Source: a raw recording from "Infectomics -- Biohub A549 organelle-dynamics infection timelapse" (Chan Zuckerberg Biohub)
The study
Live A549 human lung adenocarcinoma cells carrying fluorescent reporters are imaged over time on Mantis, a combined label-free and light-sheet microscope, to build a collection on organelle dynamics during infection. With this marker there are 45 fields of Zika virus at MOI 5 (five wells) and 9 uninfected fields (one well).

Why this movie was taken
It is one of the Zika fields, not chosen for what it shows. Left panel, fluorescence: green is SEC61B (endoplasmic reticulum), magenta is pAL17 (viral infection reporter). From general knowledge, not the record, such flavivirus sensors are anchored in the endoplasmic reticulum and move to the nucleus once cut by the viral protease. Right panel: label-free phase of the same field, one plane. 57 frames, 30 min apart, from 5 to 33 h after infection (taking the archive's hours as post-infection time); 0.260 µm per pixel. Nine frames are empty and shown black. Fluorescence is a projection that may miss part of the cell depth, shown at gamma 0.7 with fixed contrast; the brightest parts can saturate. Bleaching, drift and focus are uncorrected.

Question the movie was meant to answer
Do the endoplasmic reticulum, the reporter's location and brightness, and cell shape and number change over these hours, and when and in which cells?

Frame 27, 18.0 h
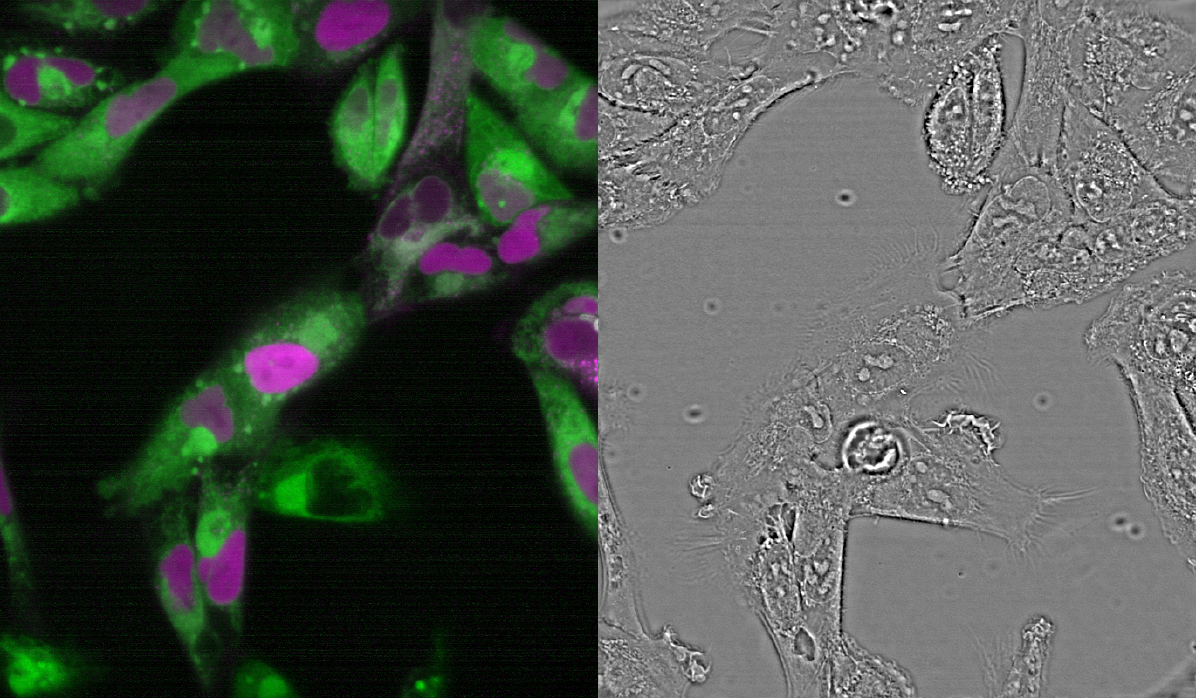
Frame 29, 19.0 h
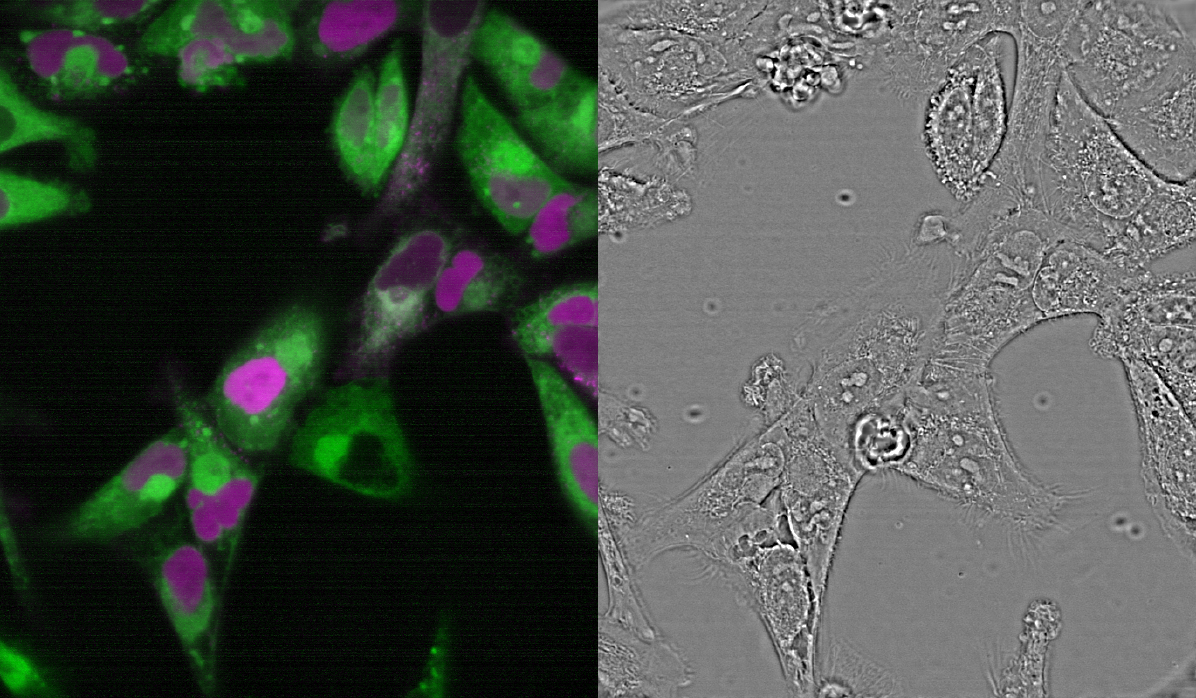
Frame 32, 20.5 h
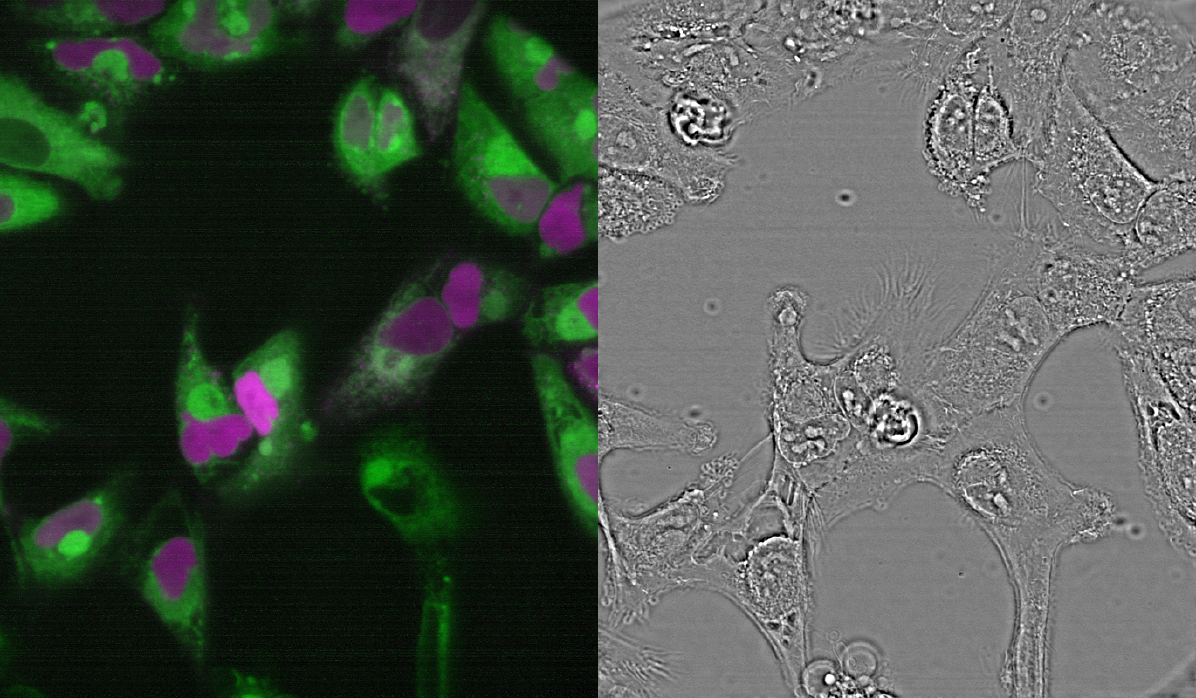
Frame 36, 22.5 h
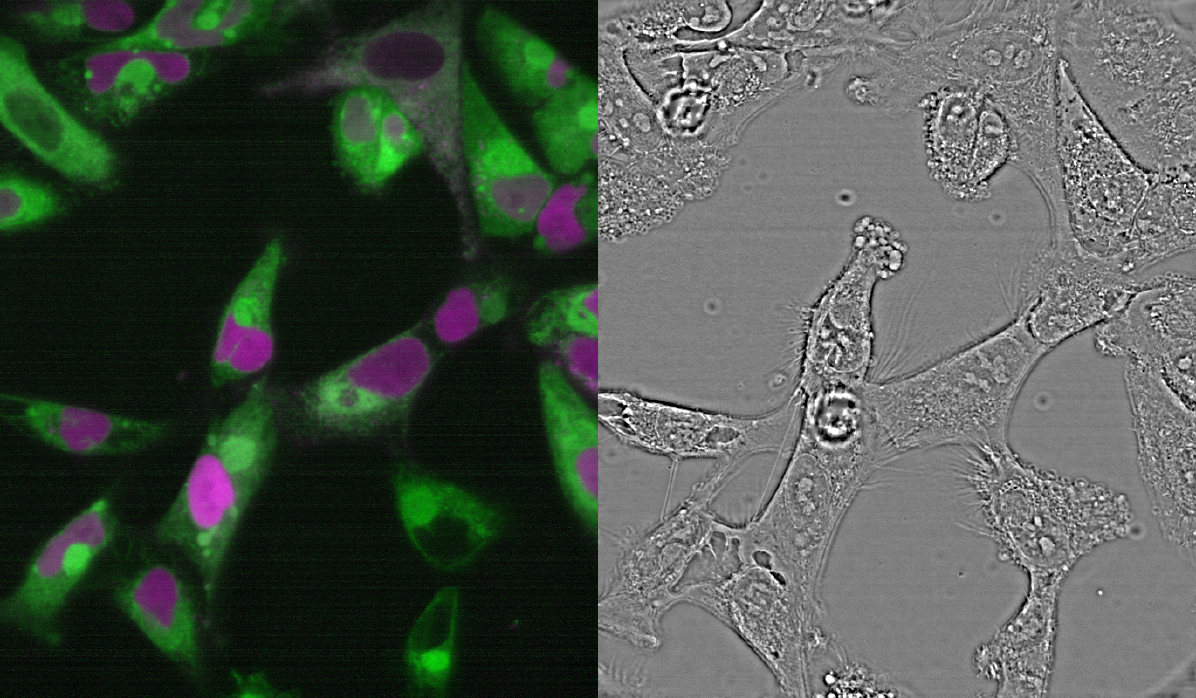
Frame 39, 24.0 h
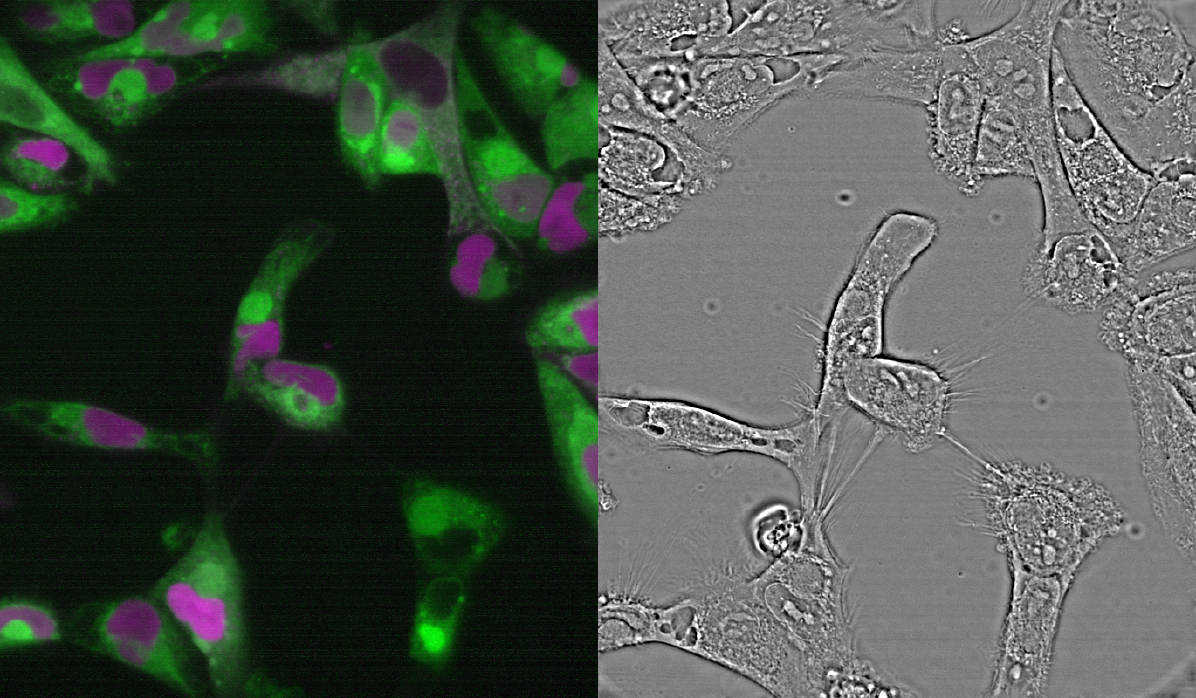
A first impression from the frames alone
The SEC61B ring appears beside a nucleus that has just folded, so it could be a pinched nuclear lobe or micronucleus rather than a viral ER compartment. Seen: the nucleus is one body at 17.5 h and two apparent lobes at 18 h. At 18.5 h a main oval lies next to a smaller SEC61B-rimmed outline. By 19 h a small SEC61B ring with a dark core sits at about that place, and it persists beside the nucleus to at least 25 h. The notes treat the folding and the ring separately. Established: SEC61B also labels the nuclear envelope, and micronuclei with poor import can lack an imported reporter. Inference: a budded or pinched lobe that no longer imports pAL17 would look like a ring with a dark core. A centrosome/Golgi zone or a replication compartment also fits. Continuity between the 18.5 h outline and the later ring is not proven at 30 min spacing.

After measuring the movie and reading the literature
Ring beside nucleus probably not a pinched-off piece
In one Zika-exposed cell, a small ring of endoplasmic reticulum was visible beside the nucleus half an hour before the nucleus folded and alongside both folded halves, so it is probably the known doughnut-shaped viral factory and not a piece of nucleus, although no DNA or viral marker was imaged.

The tests that would settle this, a DNA or lamin signal, a viral or centrosome marker, or z-planes, are not available. A core-brightness test was tried and failed its positive control. What remains is timing in one cell.

The first reader suggested that a SEC61B ring beside the nucleus, clear from 19 h, might be a lobe pinched off when the nucleus folded at 18 h, and said that a ring visible before the fold would refute this. With contrast set for this dim cell, a ring is visible at 17.5 h against the edge of an unfolded nucleus. At 18.0 h the nucleus is divided by a septum, and the ring lies below both lobes; at 19.0 h the nucleus is one oval and the ring is still outside it. Measured against other ER positions in the same frame, the 18.0 h ring is exceptional (0.18% of 2251 positions; 0 of 72 nearby), the 17.5 h ring modestly so (4.3%; 0 of 90). At 17.0 h and 18.5-19.5 h the score does not separate it from ordinary ER, so those frames rest on the eye.

The core holds 3-6 times the SEC61B of the nucleus, which looked decisive but is not. In another cell of this field, a small nuclear lobe became a ring in dense ER for one frame, with core SEC61B three times that of its sister lobes. The projection adds ER above and below, so it can make a lobe look like this ring. That lobe kept nuclear-level pAL17 and was soon gone; the ring here persists for hours and its core pAL17 falls to half the nuclear level. A damaged bleb formed earlier therefore remains possible (about 9%); one formed by the 18 h fold is unlikely (about 4%).

The likelier reading is the juxtanuclear ER toroid of Zika infection (PMC8699624; PMC13517270). Compact SEC61B blobs from 19 h are 2.3-3.7 times as dense in four Zika movies as in two control fields, with no excess at 6 h, though one Zika movie did not differ at 15.5 h. The controls share one well and look denser, so infection as the cause of this ring is inferred.

Whether such bodies generally precede nuclear lobing was checked in 7 cells: yes in 2, about simultaneous in 1, lobes first in 1, no clear lobing order in 3. No general order is claimed. Published live work already shows ER clusters converging beside the nucleus (PMC10754076), and A549 cells cluster replication vesicles at the MTOC (PMC13288479). What is new is only a ring about 2 h before reporter rise, in one cell.

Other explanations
(1) Lobe pinched off by the 18 h fold (about 4%): needs the ring to follow the fold and one lobe to go missing. Against: frames 26-27 and both lobes present with the ring. 
(2) A small nuclear bleb or micronucleus already there before 17.5 h, damaged or import-poor, blurred by ER (about 9%): not excluded; cell E shows such a lobe can mimic a ring. Against: E's ring lasted one frame and its core pAL17 stayed at or above its nucleus; this ring lasted hours with core pAL17 falling to half the nucleus, which would require failed import. 
(3) Ordinary centrosome/Golgi clearing unrelated to virus (about 7%): cannot be told apart at onset. 
(4) Vacuole or similar (about 2%): no sharp refractile body in phase. 
The cause of the brief fold is untested; a neighbouring nucleus lies close.

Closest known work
Nearest, opened: PMC8699624: ZIKV compacts ER into a juxtanuclear toroid; 60% of infected SNB19 cells at 24 h toroidal, 19% spherical; nucleus typically bean-shaped; centrosome and microtubules at the core, dsRNA near it. Same shape, site and hours; differs in cell line, fixed imaging of the ER and markers. 
PMC13517270 (opened): toroid with centrosome in hollow core, Golgi on surface or core; discrete toroid consistent only in strain MR766; the strain here is not given. 
PMC10754076 (opened): live SIM in HeLa, ER clusters converge into perinuclear compartments from about 16 h. 
PMC13288479 (opened): ZIKV/WNV replication vesicles and ER cluster at the MTOC in A549. 
PMC9640912, PMC7381349, PMC7708840: abstracts only. 
Left as new: only the live order ring, then reporter rise, in 1 cell; passages read do not show it.

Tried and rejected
Wide ring-centre search drifted; replaced by hand-placed centres with local refinement. A six-movie template ring detector missed the known ring in frames 33-38 and mostly returned blebs, so its counts are discarded, as is the 'cored' sub-count of a check. Core SEC61B as proof of non-nuclear identity: rejected after cell E. Control nuclear-like bodies: mixed picks, some core values well above the nucleus (41 vs 9, 24 vs 12), some equal (16 vs 15), again showing that this test does not discriminate. Blob counts include puncta and debris, and depend on local confluence.

